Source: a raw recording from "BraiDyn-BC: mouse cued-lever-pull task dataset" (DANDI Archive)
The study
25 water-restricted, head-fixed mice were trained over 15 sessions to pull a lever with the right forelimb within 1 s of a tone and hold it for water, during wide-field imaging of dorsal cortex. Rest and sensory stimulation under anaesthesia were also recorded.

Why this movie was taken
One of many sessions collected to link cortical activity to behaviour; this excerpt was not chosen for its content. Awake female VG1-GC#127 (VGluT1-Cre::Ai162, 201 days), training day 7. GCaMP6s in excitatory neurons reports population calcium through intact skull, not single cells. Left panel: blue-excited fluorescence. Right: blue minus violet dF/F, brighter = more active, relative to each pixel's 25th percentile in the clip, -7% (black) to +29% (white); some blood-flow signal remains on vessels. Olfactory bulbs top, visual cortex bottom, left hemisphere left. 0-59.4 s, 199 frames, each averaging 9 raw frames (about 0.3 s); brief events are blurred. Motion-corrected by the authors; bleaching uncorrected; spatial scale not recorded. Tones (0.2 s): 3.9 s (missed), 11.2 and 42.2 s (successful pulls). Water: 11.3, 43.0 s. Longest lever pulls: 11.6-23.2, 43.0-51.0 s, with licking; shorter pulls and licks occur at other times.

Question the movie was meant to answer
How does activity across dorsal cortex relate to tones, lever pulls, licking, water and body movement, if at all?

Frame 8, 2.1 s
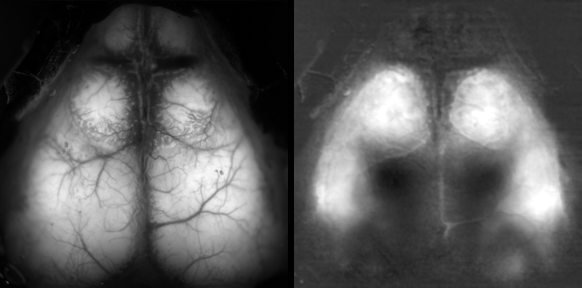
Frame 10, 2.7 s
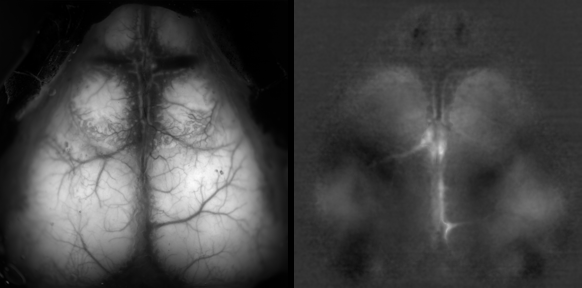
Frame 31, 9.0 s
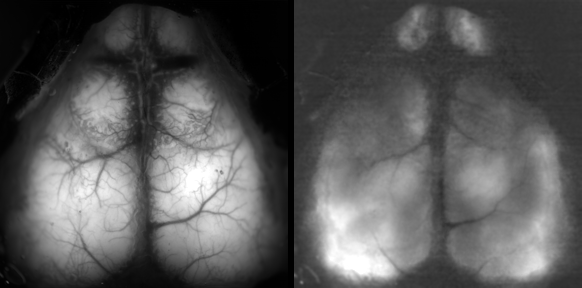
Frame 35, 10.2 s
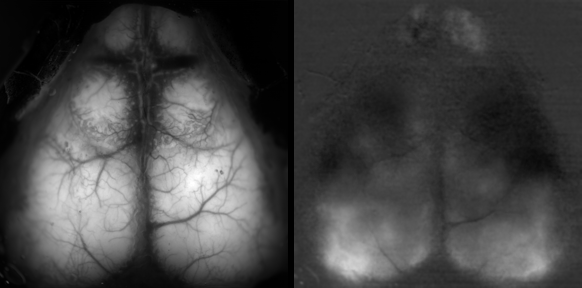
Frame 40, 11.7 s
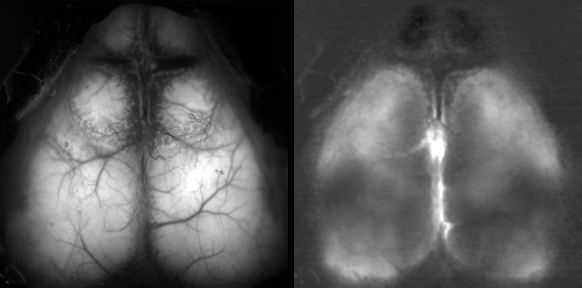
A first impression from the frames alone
Stereotyped, near-symmetric one-frame bursts that occur with and without a tone. Seen: at 2.1 and 42.6 s almost the same frontal-plus-lateral pattern appears within one 0.3 s frame. Frame 126 shares its frontal-lateral part and adds the rest of the cortex. Signal in the hottest areas reaches about 20-29%. Only the 42.6 s burst follows a tone; the 2.1 s burst has no recorded lick or pull in its frame. Established: interictal-like events in some GCaMP6 lines are symmetric, exceed 10% and favour frontal, motor and somatosensory cortex (PMC5604087). Inference: the bursts could be abnormal synchrony, or a normal preparatory, arousal or twitch event. If abnormal, averaging trials could mistake one for a cue response.

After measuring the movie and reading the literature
One mouse shows spike-like two-sided brain flashes
In three one-minute clips of one mouse, the front and outer cortex of both sides flashed together 20 times for about half a second, against once in clips of three other mice; the flashes resemble known seizure-like events, but 12 of the 20 came close to the start of licking and nobody recorded the brain's electrical activity, so the cause is untested.

What cannot be shown comes first: there is no field potential, no face video and no 30 Hz trace, so whether these bursts are abnormal is untested.

What is seen is solid. At 2.1, 37.5 and 42.6 s, 3 of 3 reported bursts are present: frontal cortex of both hemispheres rises 23-26% between consecutive frames, with the lateral somatosensory margin, and mostly decays over two or three frames. The uncorrected blue image shows the same rise and the picture does not move. Averaging nine raw frames can blur such events but not create them. The three bursts are not independent of behaviour: one precedes and two contain a lick onset.

The comparison across animals is the informative part. By one criterion the affected mouse has 20 events in three clips (3, 9, 8), and three other mice have 1 in three clips (0, 0, 1). Sweeping the criterion gives 14-20 against 0-4, and scaling by each clip's own spread gives 18 against 2. The claim is limited to frontal-lateral and cortex-wide bursts: two of the other mice have 6 and 7 sharp events in visual cortex, and one mouse's single event is as tall on the spread scale. One affected mouse of four says nothing about how common this is in the line.

The form fits the epileptiform events of PMC5604087: brief, above 10%, bilateral, fronto-somatosensory, about 0.1 Hz, in some animals only. The line combines a Slc17a7 Cre driver with tTA-driven GCaMP6s, related to combinations with rare events. 5 of 20 have no lick or lever contact nearby, and on day 5 bursts fall in quiet moments.

Several measurements point the other way. 12 of 20 lie near a lick onset, where 4-5 are expected (p = 0.0003-0.002). None occurs in 45 s of sustained licking, as a state effect would also give. Maps vary, with some pairs anticorrelated. Contact-free bursts are slightly smaller. Movement is not reduced at bursts on days 7 and 14. Movement-initiation activity or a synchronised quiet state therefore remain serious rivals, although 26 of 38 lick onsets have no burst. I put interictal-like events at about 50%.

The source paper does not mention them in the passages read. I found no open report for Ai162, but the paper introducing the line could not be read. What is left as new is a candidate case in an untabulated genotype and its timing around licking. For users of this dataset, these events should be checked before lick- or cue-aligned averages from this mouse are interpreted: 30 Hz width-prominence plots in all 25 mice including rest sessions, face video at the contact-free bursts, then frontal field potentials.

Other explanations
1. Normal but large movement-initiation activity or facial twitch, about 28%. FOR: lick-onset association surviving the restricted null (12 of 20, p = 0.002); lever association p = 0.018-0.019; contact-free bursts somewhat smaller (19.8 vs 23.5%, n = 5 and 15); mouse 117 has one 21%, 1.05 s event at a lick and pull onset. AGAINST: 26 of 38 lick-bout onsets in this mouse have no burst; 5 of 20 bursts have no contact; other mice's lick and pull activity is mostly broader. A twitch invisible to spout and load cell is not excluded.
2. Synchronised state in quiet disengagement, about 17%. FOR: 0 of 20 in 44.9 s of long lick bouts (4.7 expected, p = 0.006); low load on day 5; variable maps; PMC7758730 links disengagement to global synchrony. AGAINST: 20-30% amplitude; mouse 117 has none; load at bursts on days 7 and 14 equals the clip mean (0.97 vs 1.01, 1.01 vs 1.00).
3. Tone or startle response, about 4%: 3 of 20 fall 0-0.9 s after a tone (null 1.0, p = 0.067).
4. Artefact of motion, lamp, splice, blood-flow correction or averaging, about 1%. The later midline and vessel brightening is a separate blood-flow residue.
Mixed cases, such as epileptiform events triggered at movement onset, are possible and are counted under the main explanation.

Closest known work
Nearest, opened: PMC5604087. SAME: brief, large (>10% dF/F), nearly always bilateral events in somatosensory, motor and frontal cortex, visual usually weak, about 0.1-0.5 Hz, separated by prominence and width, in some animals only. DIFFERS: field potentials there; mainly Emx1-Cre;Ai93 GCaMP6f; no Ai162 in its incidence table; Slc17a7-Cre;Camk2a-tTA;Ai93 1/5, Slc17a7-Cre;Ai95 0/7, Emx1;Camk2a;Ai94 1/4. LEFT AS NEW: a candidate case in VGluT1-Cre::Ai162, and the timing relative to licking.
PMC7758730 (opened by keywords): engagement lowers global synchrony; results held in lines that can show interictal activity.
PMC9671502 (opened by keywords): upcoming lever pulls decodable from bilateral activity, best from limb somatosensory then motor cortex, in Ai93/Ai94 mice. Supports normal pre-movement signals; the passages read do not describe half-second bursts.
PMC5550430 (not opened; abstract opening): drug-induced focal seizures and interictal events.
PMC6086366 (Daigle 2018, Ai162 line): not in the open collection, so its own screening is unknown. Searches returned no Ai162 report.

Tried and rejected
Artefact tests were negative. Independence from licking: rejected. Exact stereotypy: rejected; a frontal-lateral core recurs but posterior extent varies. Large sharp events unique to this mouse: rejected for visual cortex, where mice 48 and 66 have 6 and 7 above 14%; mouse 48 also has one sharp frontal event above 14% and mouse 66 one in lateral S1. On a per-clip spread scale mouse 66 reaches 7.0. Tone locking: not significant. Low movement at bursts: day 5 only. Strictly-before-lick timing: 7 of 20, p = 0.07. Thresholds were chosen after seeing the clusters, then swept; p-values are descriptive, events come from one animal, and ROIs were fixed in pixels, not registered across mice.

